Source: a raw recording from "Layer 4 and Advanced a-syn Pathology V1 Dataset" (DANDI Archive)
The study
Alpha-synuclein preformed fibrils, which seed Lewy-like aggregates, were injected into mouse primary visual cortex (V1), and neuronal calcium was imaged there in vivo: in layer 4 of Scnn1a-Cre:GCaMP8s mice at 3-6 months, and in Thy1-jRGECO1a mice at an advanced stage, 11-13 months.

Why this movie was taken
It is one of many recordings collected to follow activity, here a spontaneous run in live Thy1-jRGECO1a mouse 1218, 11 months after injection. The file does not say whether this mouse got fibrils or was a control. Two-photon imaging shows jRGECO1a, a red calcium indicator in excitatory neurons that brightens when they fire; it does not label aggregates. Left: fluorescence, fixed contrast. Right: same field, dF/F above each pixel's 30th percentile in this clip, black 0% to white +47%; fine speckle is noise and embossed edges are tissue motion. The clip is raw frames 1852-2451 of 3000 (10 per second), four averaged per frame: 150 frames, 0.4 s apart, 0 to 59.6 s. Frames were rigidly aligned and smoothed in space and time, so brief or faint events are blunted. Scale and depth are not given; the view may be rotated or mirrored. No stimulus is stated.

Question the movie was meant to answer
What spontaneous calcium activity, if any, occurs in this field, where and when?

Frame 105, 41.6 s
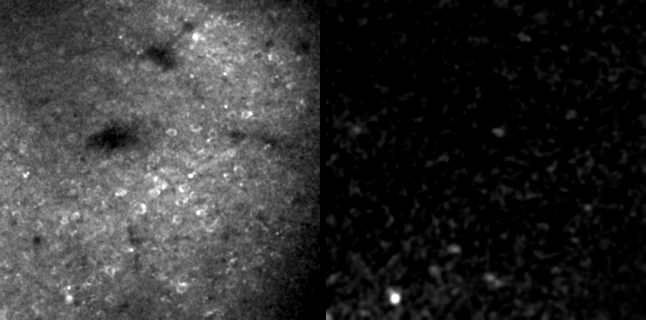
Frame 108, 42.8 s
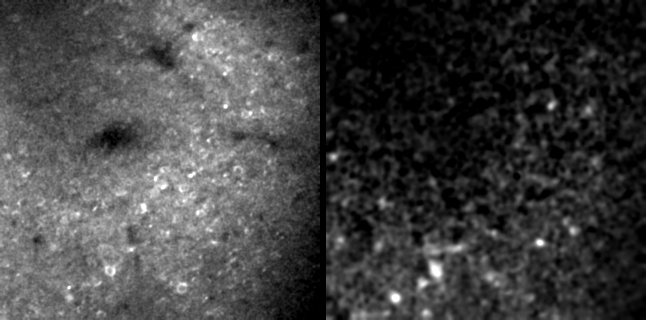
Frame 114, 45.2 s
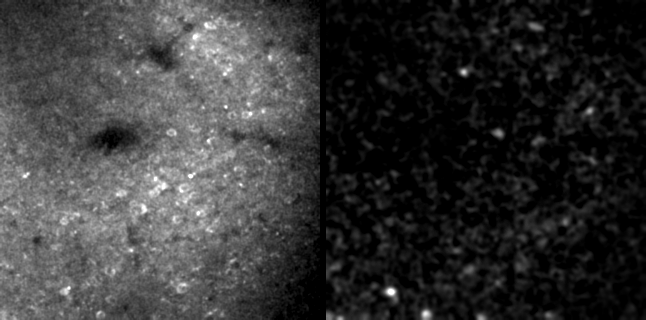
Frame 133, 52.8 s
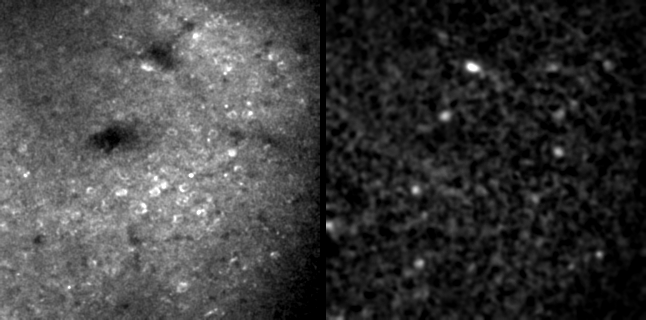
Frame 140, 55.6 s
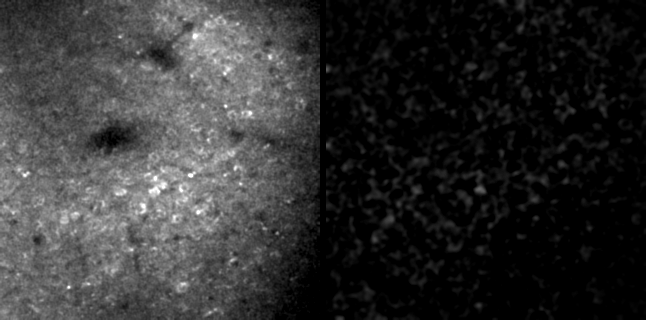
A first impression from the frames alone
Sources prominent in the two tissue-shift episodes also rise outside them, and the clip ends in a state like the prelude to the second shift. Seen: the large ring-shaped neuron is raised at 40.8 s and the elongated source faintly at 41.6 s, before rings lose contrast at 42.8-44.0 s. Both are faintly raised at 56.0 s and again at 58.8 s, when most rings are sharp. The farther dot-side soma is very strong at 41.6 s, just before the second shift, and again at 58.8-59.6 s. Inference: these cells may truly fire around movement onset, as arousal or pre-movement activity. Alternatively, structures lying just out of plane may be the first to register a very small axial shift. The first shift was not clearly preceded by the farther dot-side soma, so the prelude is not fixed.

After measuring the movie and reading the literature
Three neurons brighten, not reliably before tissue shifts
Three cells in one mouse's visual cortex brightened outside, as well as during, two episodes when the tissue slipped out of focus; at least two of them probably really fired, but they were clearly bright before only one of the two slips, so they do not foretell the next one.

Two-photon imaging of a living brain confuses neurons that fire with neurons that slide into focus when the animal moves. The tests that would settle this, a z-stack, running records and the frames after this clip, could not be run. The test for a repeatable prelude came out against it: each of the three named cells was clearly bright before 1 of 2 shifts.

The brightening is real. A ring-shaped neuron rises at 40.8 and 58.8 s, more than ten times its quiet noise; its elongated neighbour rises weakly at 41.6, 56.4 and 59.2 s; a farther soma flashes at 41.6 and 59.2 s. At 56.0 s the ring is within its usual wandering, so that detail fails.

Firing or focus? I measured the shift from pixels away from active sites. It creeps up slightly at 40.8, 50 and 58.8 s, so small movement is plausible. Yet among other frames with the same shift, 0 of 41 and 0 of 29 had a ring as bright as at 40.8 and 58.8 s, and 0 of 50 a farther soma as bright as at 41.6 s. The elongated cell is undecided. Firing in two cells is therefore likely but inferred. In the first shift the ring rises with the tissue, both reaching half-height at 23.4 s, so displacement may contribute there.

Do they forecast shifts? Outside the shifts the ring rose four times: one was followed by a shift, two were not, one ran into the clip's end. Evidence the other way: all three cells were unusually high before the second shift, and the farther soma was marginally high, but falling, before the first. The end resembles the prelude only through the named lower-left cells: correlation 0.36, or 0.06 without them. In none of six movies did the same sites rise before two image changes, two of those tests being weak. No other movie shows these cells.

Could processing do it? Averaging four frames and smoothing blur timing by up to about a second, and the ring's tie with shift 1 is finer than the 0.4 s sampling supports. They would not create flashes in single cells, or fully explain a lead of 1.2-2 s. The excerpt does matter: it hides what followed, and its last frame degrades in all six movies.

The nearest paper opened, PMC7318612, shows axial motion distorting V1 signals; PMC5030095 shows a minority of excitatory V1 neurons responding to locomotion. Only this instance is new. Injection status is unknown, so nothing here bears on alpha-synuclein.

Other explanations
1. Pure axial micro-shift, out-of-plane cells first to register it (about 10%). For: brightening and dimming pixels elsewhere move slightly the shift way at 40.8, 50 and 58.8 s; ring tracks shift 1; elongated source fails the matched test in places. Against: at matched index the ring and farther soma are not as bright; farther soma is only 0.13 and 0.25 at the shift peaks. A different axis of tilt could escape the index.
2. Preparatory firing before movement onset (about 5%). For: all three rise 1.2-2 s before shift 2. Against: 1 of 2 shifts; ring has 2 uncensored rises with no shift following; no shared prelude sites in 6 movies; no running or pupil record.
3. Independent spontaneous firing, overlap with shifts by chance (about 8%). For: farther soma. Against: ring peaks in both shifts; site patterns during the two shifts correlate 0.73, though displaced tissue alone could give that.
4. Neuropil bleed, lateral motion, noise or processing (about 2%). Against: local background subtracted; field mean as high near 32.8 s without a ring rise; residual lateral shift at most about 0.6 px; cells visible in crops.

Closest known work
Nearest: PMC7318612 (passages read). Axial shifts of microns during locomotion in mouse V1 change intensity and the apparent correlation with running. Same confound. Differs: synaptic boutons with a blood-vessel z reference; a passage suggests larger structures change relatively little over a few microns.
PMC5030095 (passages read): 28% of V1 excitatory neurons respond to locomotion in darkness, 47% with visual stimulation. Same: a movement-related subset. Differs: running measured; no tissue-shift prelude in the passages read.
PMC8643497 (passages read): striatal fibril injection raises spontaneous and whisking-related activity in somatosensory layer 2/3; counts activity from 1 s before whisking. Differs: area, injection, known groups.
Left as new: only this instance in these three cells, not a principle.

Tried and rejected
Tests the claim needs that could not be run: z-stack position, running or pupil, raw frames after 2451, all 3000 frames, the same cells in another run. 
Single-episode templates took baselines just before each shift and gave false dips near 20 and 39 s; replaced by a pooled template. A linear ring-versus-index prediction (0.03-0.11 versus 0.18-0.21 seen) assumed linearity; the matched-index test replaces it. It does not cover a different shift axis: shift 1 has a second image state at 25.6-26.4 s (r=0.27 with the first).
The earlier phrase 'weak in the largest shift' for the farther soma is withdrawn; the two shifts are about equal by index.
Last frame as onset of a third shift rejected: last-frame correlation drops in 6 of 6 movies.
Prelude control: sites during the two shifts correlate 0.73, sites before them 0.00-0.02 for four window lengths.

